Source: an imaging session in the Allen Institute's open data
# The cells that take over when there is nothing to see: the upper layers of visual cortex in a drowsy mouse

When the screen went blank while this mouse was fairly alert, most of the cells recorded in its visual cortex fell quiet, and a few dozen neurons did the opposite. They came on over several seconds and stayed on, until 4% of the recorded cells were producing more than half of all the clear activity. When the mouse was drowsy they faded, and slow waves ran through the rest of the population. Each time the pupil widened, they tended to return.

This session therefore holds two kinds of "spontaneous" activity, carried by largely different cells. It also holds a lucky accident. The mouse roused itself and began to run halfway through a set of photographs, so the same neurons saw the same pictures in two very different states, minutes apart.

## The circuit and the experiment

Layer 2/3 of primary visual cortex receives visual signals from layer 4 and the thalamus and sends its output to other cortical areas. Its excitatory cells fire sparsely. They are held in check by local inhibitory cells and are influenced by inputs that report arousal and movement.

Here the excitatory cells of a four-month-old female mouse carried the calcium indicator GCaMP6s. Six planes, 146 to 226 micrometres deep, were imaged six times a second for an hour. Many cells appeared in more than one plane, and 1,618 outlines came down to about 1,215 neurons. "Activity" below means the summed size of their clear calcium events, which probably reflect bursts more than single spikes. The median cell had 1.7 events a minute. The glow of the surrounding axons and dendrites, the neuropil, was subtracted from each cell and also serves as a measure of the local network as a whole.

The mouse was head-fixed, free to run, and had no task. It saw drifting gratings, either full-screen or in a patch, as well as flashed spots, photographs, a two-minute film and five minutes of plain grey.

The ordinary visual properties were present. Picture-specific activity peaked about 0.2 seconds after a picture appeared. At a threshold that 1% of cells would pass by chance, 27% distinguished among full-screen gratings, 28% among patches and 26% among 118 photographs, while 57% responded repeatably to the film. Spots revealed a receptive field in 13%, and 70% of those cells responded best to a dark spot. All measurements here come from this one session; other work is named where it is used.

## Drowsiness brings broad, shallow waves

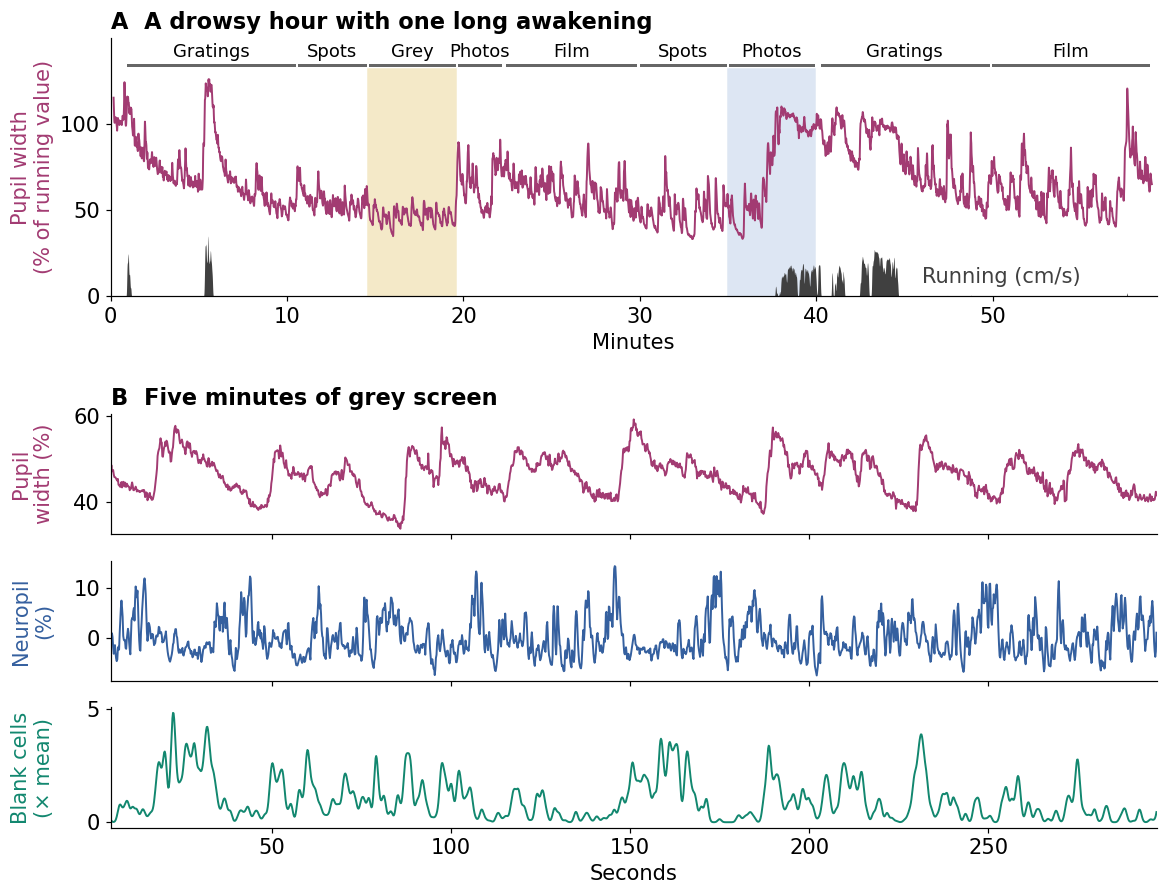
The mouse ran for only 10% of the session, mostly in one seven-minute spell (panel A). During the five minutes of grey, its pupil was 47% of its running width and its eyelids were half closed. One stretch of twelve minutes passed without a detected saccade, the quick jump by which the eye changes position. The pupil traced a sawtooth, shrinking slowly and springing open about every 27 seconds (panel B).

In this state the neuropil surged about 15 times a minute. A typical wave lasted 0.9 seconds and raised fluorescence by 7%. The signal was nearly the same in the top and bottom planes (correlation 0.91) and on opposite sides of the field (0.97). Waves grew as the pupil shrank (correlation −0.43). These fluctuations were 2.5 times as large as just before the first stimulus, when the pupil was wide.

For all their reach, the waves drew few cells into clear events. A typical wave contained events from 35 cells, against about 20 in a random interval of equal length. The membership kept changing, so that 72% of cells were active in at least one of the 71 waves, against a little over half in as many random intervals.

The likely cause is the synchronised activity that cortex and thalamus fall into when arousal is low. Head-fixed mice are known to fall asleep often during imaging (Turner and colleagues, 2020), but without electrical recordings drowsiness and light sleep cannot be told apart here. The link to the pupil also had limits: brief dilations during the spots and the film did not reliably shrink the fluctuations.

## Fifty-two cells prefer a blank screen and an alert mouse

Before the first stimulus, when the screen was presumably grey, 52 cells were repeatedly active, at more than five times their level during the first gratings and film. Call them blank cells. Almost any stretch of time singles out some cells in this way, so what matters is how they behaved during the rest of the hour.

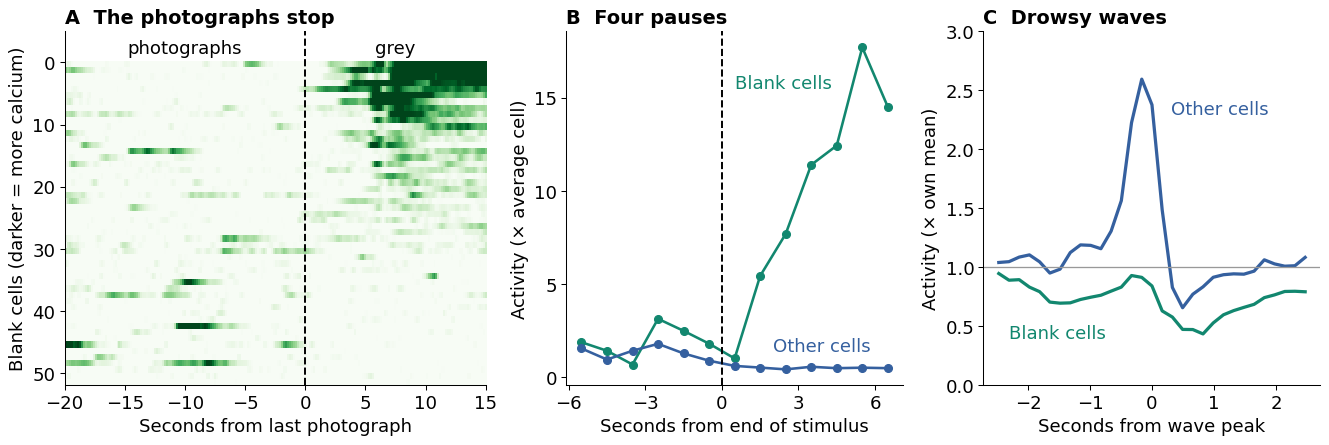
Four later pauses between stimuli lasted 5 to 15 seconds. In them, blank-cell activity rose 6.8-fold, and at least fivefold on every occasion. The other cells dropped to a third overall, though hardly at all after full-screen gratings. Blank cells then supplied 56% of all activity, compared with 7% during the 118 photographs. By a more lenient measure that admits small, noisy events, their share in the pauses was about a quarter. They also rose about fivefold on the 16 trials when a grating was omitted.

The rise was slow: nothing in the first second, then a climb over about five seconds (panel B). Mean pupil width changed by less than 10% across these transitions, so a jump in arousal is an unlikely explanation. In the longest pause (panel A), a step at five seconds coincided with a saccade, but the other three pauses brought a climb without one.

The group was uneven. Thirty-seven cells rose and ten fell. The ten strongest supplied 64% of the group's activity in the pauses, although the remainder still tripled theirs.

A blank screen was not enough. In a four-second pause and at the start of the long grey period, both with a small pupil, the cells did not rise. Through the long grey period they followed the pupil's sawtooth, with a correlation of 0.52, where time-shifted comparisons never exceeded 0.23. Their activity led the pupil by about 0.8 seconds. They were 3.7 times as active in the widest third of pupil sizes as in the narrowest, while the other cells fell to 0.6 times. The running wheel was still throughout. Blank cells also followed the pupil during the spots (about 0.6) and the second block of film (0.5), though not the first (0.04).

They largely sat out the waves (panel C). Near a wave's peak, other cells reached 2.6 times their average activity and blank cells only 0.9 times. This is not simply how busy cells behave, because equally active cells outside the group reached 2.4 times. A shift of focus is also an unlikely source of the pause response: blank cells seen in two planes rose in both the upper and the lower one.

Blank cells were scattered across the field and through all six depths. They were not blind. Only 12% distinguished among full-screen gratings, but 65% had repeatable activity during the film. After one pause the group stayed just as active for the first 15 seconds of film, so some scenes suit them as well as grey does.

Other work offers a mechanism. Cortical neurons range from "choristers", which follow the population, to "soloists", which do not (Okun and colleagues, 2015). Inhibitory somatostatin cells respond to high contrast. The VIP interneurons that inhibit them are active during running and are suppressed by high contrast (Millman and colleagues, 2020). Removing contrast may therefore lift somatostatin inhibition, and my guess is that blank cells are the excitatory cells most sensitive to this release. This explains their link to arousal less well, because running in front of a grey screen excites most somatostatin cells too (Dipoppa and colleagues, 2018). Their slow climb could reflect recovery from adaptation or mutual excitation. No inhibitory cells were identified here, and none of these ideas was tested.

## Waking recruits cells and improves the picture code

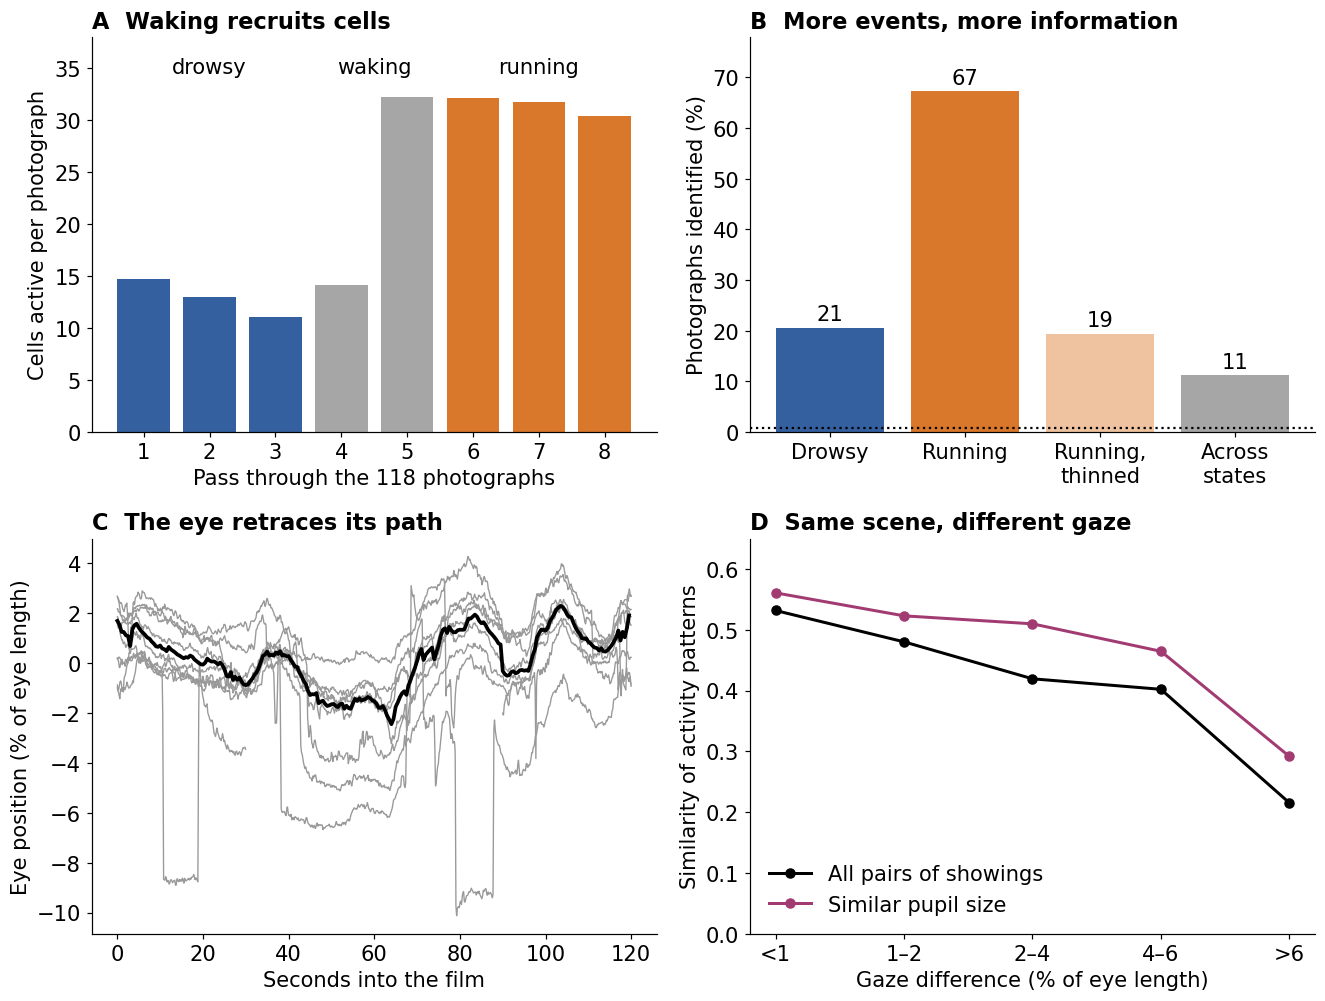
The 118 photographs were shown eight times, at about three pictures a second. The mouse was drowsy for the first three passes, roused during the next two, and ran through most of the last three.

The number of cells active during each picture rose from 13 to 31, or from about 1% to 2.6% of the population (panel A). Activity rose 2.6-fold, or 1.5-fold by the lenient measure. Among picture-selective cells, 70% more than doubled their activity and 6% lost more than half.

The population became far more informative. Given two passes as a reference, the pattern on a third identified the picture 21% of the time in drowsiness and 67% during running, where chance is under 1% (panel B). The pictures came in two fixed orders, so neighbouring pictures helped. With a single reference pass in the other order, the scores were 9% and 38%.

When running events were discarded at random until they were as scarce as drowsy ones, accuracy fell from 67% to 19%. Among clear events, sheer number is thus enough to explain the improvement. With small events included, however, running kept an advantage at equal total activity (35% against 18%), so number is probably not the whole story.

Running is known to amplify visual responses (Niell and Stryker, 2010), probably through neuromodulators and reduced inhibition. Here that would lift more cells over the threshold for a burst. But this was a single awakening, in which the eyelids opened, the pupil doubled in width and the legs moved, and their contributions cannot be separated.

Two results argue against a simple arousal dial. Running raised activity during grating patches only 1.3-fold, compared with still but fairly alert trials. And in an easier set of twelve photographs, seen without running, identification barely depended on pupil size (76% when small, 80% when large). There the eyelids stayed about 80% open, against about 60% in the drowsy passes, so drooping lids may explain part of the drowsy deficit.

## The eye follows the film, and the active cells change with gaze

Drowsy and running patterns were not interchangeable. A reference from one state identified only 11% of pictures in the other, which is worse than the drowsy state managed alone. One might conclude that arousal rewrites what cells prefer. But on waking, the eye also moved by about a tenth of the length of the eye opening, so each cell was probably looking at a different part of each photograph.

The film shows how much this can matter. The eye drifted along nearly the same path at every showing (panel C). Its slow movements correlated at 0.60 between showings, against less than 0.1 by chance, and changes in pupil size did not account for this. Full-screen gratings also pulled the eye in a direction that depended on their motion. This is very probably the optokinetic reflex, which steadies a moving scene on the retina, and it kept working in a mostly drowsy animal.

Occasional saccades knocked the eye off this path. When gaze matched between two showings of a scene, the population patterns correlated at 0.53. At the largest gaze differences they correlated at 0.22 (panel D). When pupil sizes were similar, the correlation still fell by a third to a half, though that estimate rests on only a few excursions of the eye. Gaze and pupil differences had effects of about equal size, and elapsed time had about an eighth as much.

Saccades themselves belonged to arousal. Of 72 detected, 79% fell in the fifth of the session when the pupil was widest, and population activity rose by about half just after them. Changes in behaviour are known to masquerade as drift in the visual code (Sadeh and Clopath, 2022). In this mouse, part of the effect of "state" is probably just where the eye was pointing.

## A screen full of fine stripes turns the network down

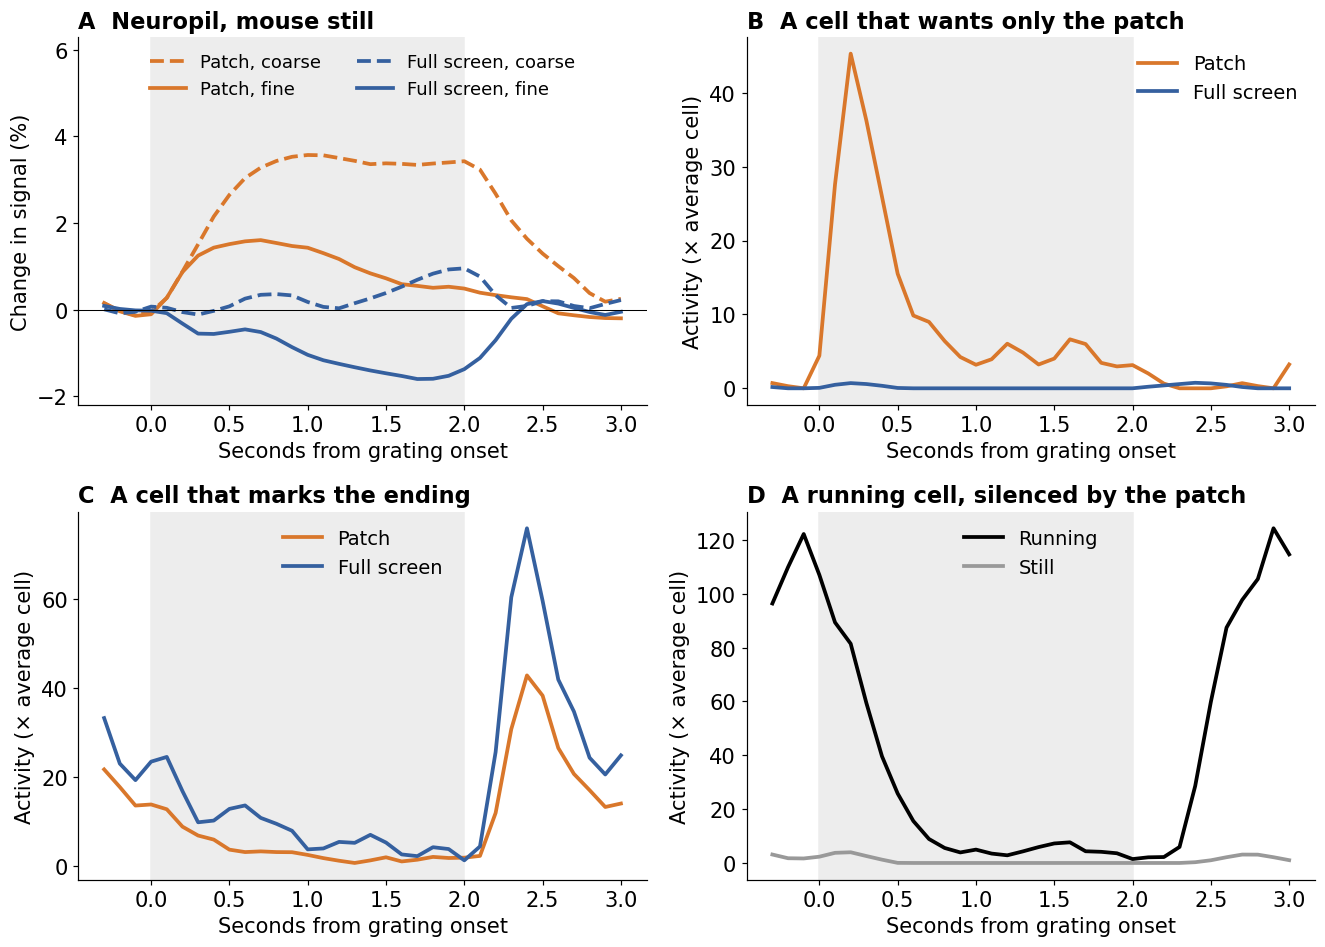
With the mouse still and pupil sizes similar, a patch of grating produced 1.6 times as much activity as a full screen of it. A coarse patch raised the neuropil signal by 3.4%. A full screen of finer stripes, at 0.08 rather than 0.04 cycles per degree, lowered it by 1.5% relative to the preceding grey (panel A; shading marks the grating). The signal bounced back when the stripes vanished, on 81% of 80 trials.

The cells, taken together, were about 1.5 times as active just after this stimulus as during its final second. A small minority produced most of that rebound. The twenty strongest rebounders in one block of gratings together rose at least eightfold in the other block, some 40 minutes away, while the remaining cells changed little. Only four or five of the twenty were blank cells, so the quick rebound and the slow climb belong mostly to different neurons.

The probable mechanism is surround suppression, in which large patterns recruit somatostatin cells that inhibit their excitatory neighbours (Adesnik and colleagues, 2012). It was far from universal. Among 491 grating-selective cells, 44% responded at least twice as strongly to the patch, but 39% responded at least twice as strongly to the full screen. The two sizes came in separate blocks, and 29% and 22% kept these preferences both early and late in the session. Some cells that favoured the full screen may have had receptive fields that the patch missed.

## Three unusual cells

The most extreme cells in the volume hardly fit the textbook picture of an orientation detector. These three were picked for being extreme, so they show what is possible here and not what is typical.

One, 178 micrometres deep, responded to the onset of the patch on 120 of 184 trials and to the full screen on 3 (panel B). It answered all twelve directions, each on roughly half of the trials or more, and did so both early and late in the session. Flashed spots revealed no receptive field in it, so being small was not enough. Pooled input from many orientations with a powerful surround could produce this, as could sensitivity to the patch's edge.

A second, at 210 micrometres, marked endings (panel C). It fired just after 63% of fine full-screen gratings and 19% of coarse ones, peaking about 0.4 seconds after they vanished. It rebounded most after the stimulus that suppressed the network most, as expected of a cell escaping from inhibition.

A third, at 226 micrometres, was 29 times as active during running as at rest. Yet while the mouse ran, grating patches shut it down, and it was about 16 times as active in the gaps as during the patches (panel D). The few full-screen gratings seen while running did the same. It behaves as though movement supplies its drive and a grating vetoes it.

## Cells that respond to nothing, and cells that may like the dark

Only 151 cells, 12%, showed no dependable response to any stimulus. Many may just be hard to measure. They made up 27% of the quarter of cells with the weakest signals and only 4% of the quarter with the clearest. As a group they were half as active as the rest, yet they joined the drowsy waves fully, at 2.7 times their average activity. They are connected to the network, and the hour may not have included what they prefer.

The last half-minute suggests one such preference. After the stimuli ended, the pupil abruptly more than doubled in width, most likely because the screen went dark, although this was not logged. Thirty-two cells, picked for their activity in that stretch, produced 84% of the total. Only four were blank cells. The recording also seems to have begun in darkness, and 9 of the other 28 fired in those first four seconds, compared with 11% of ordinary cells. But so did about 40% of blank cells, and the two strongest of the 28 stayed silent.

The evidence is thin, but it hints that grey and darkness each have their own small population. Of the 13 cells that had clear signals and answered no stimulus, eight belonged to one of these two groups, mostly the blank cells. Some overlap is expected, since both groups were chosen for being quieter during stimuli. Still, for such cells, the condition an experimenter would treat as the baseline may be the one that drives them best.

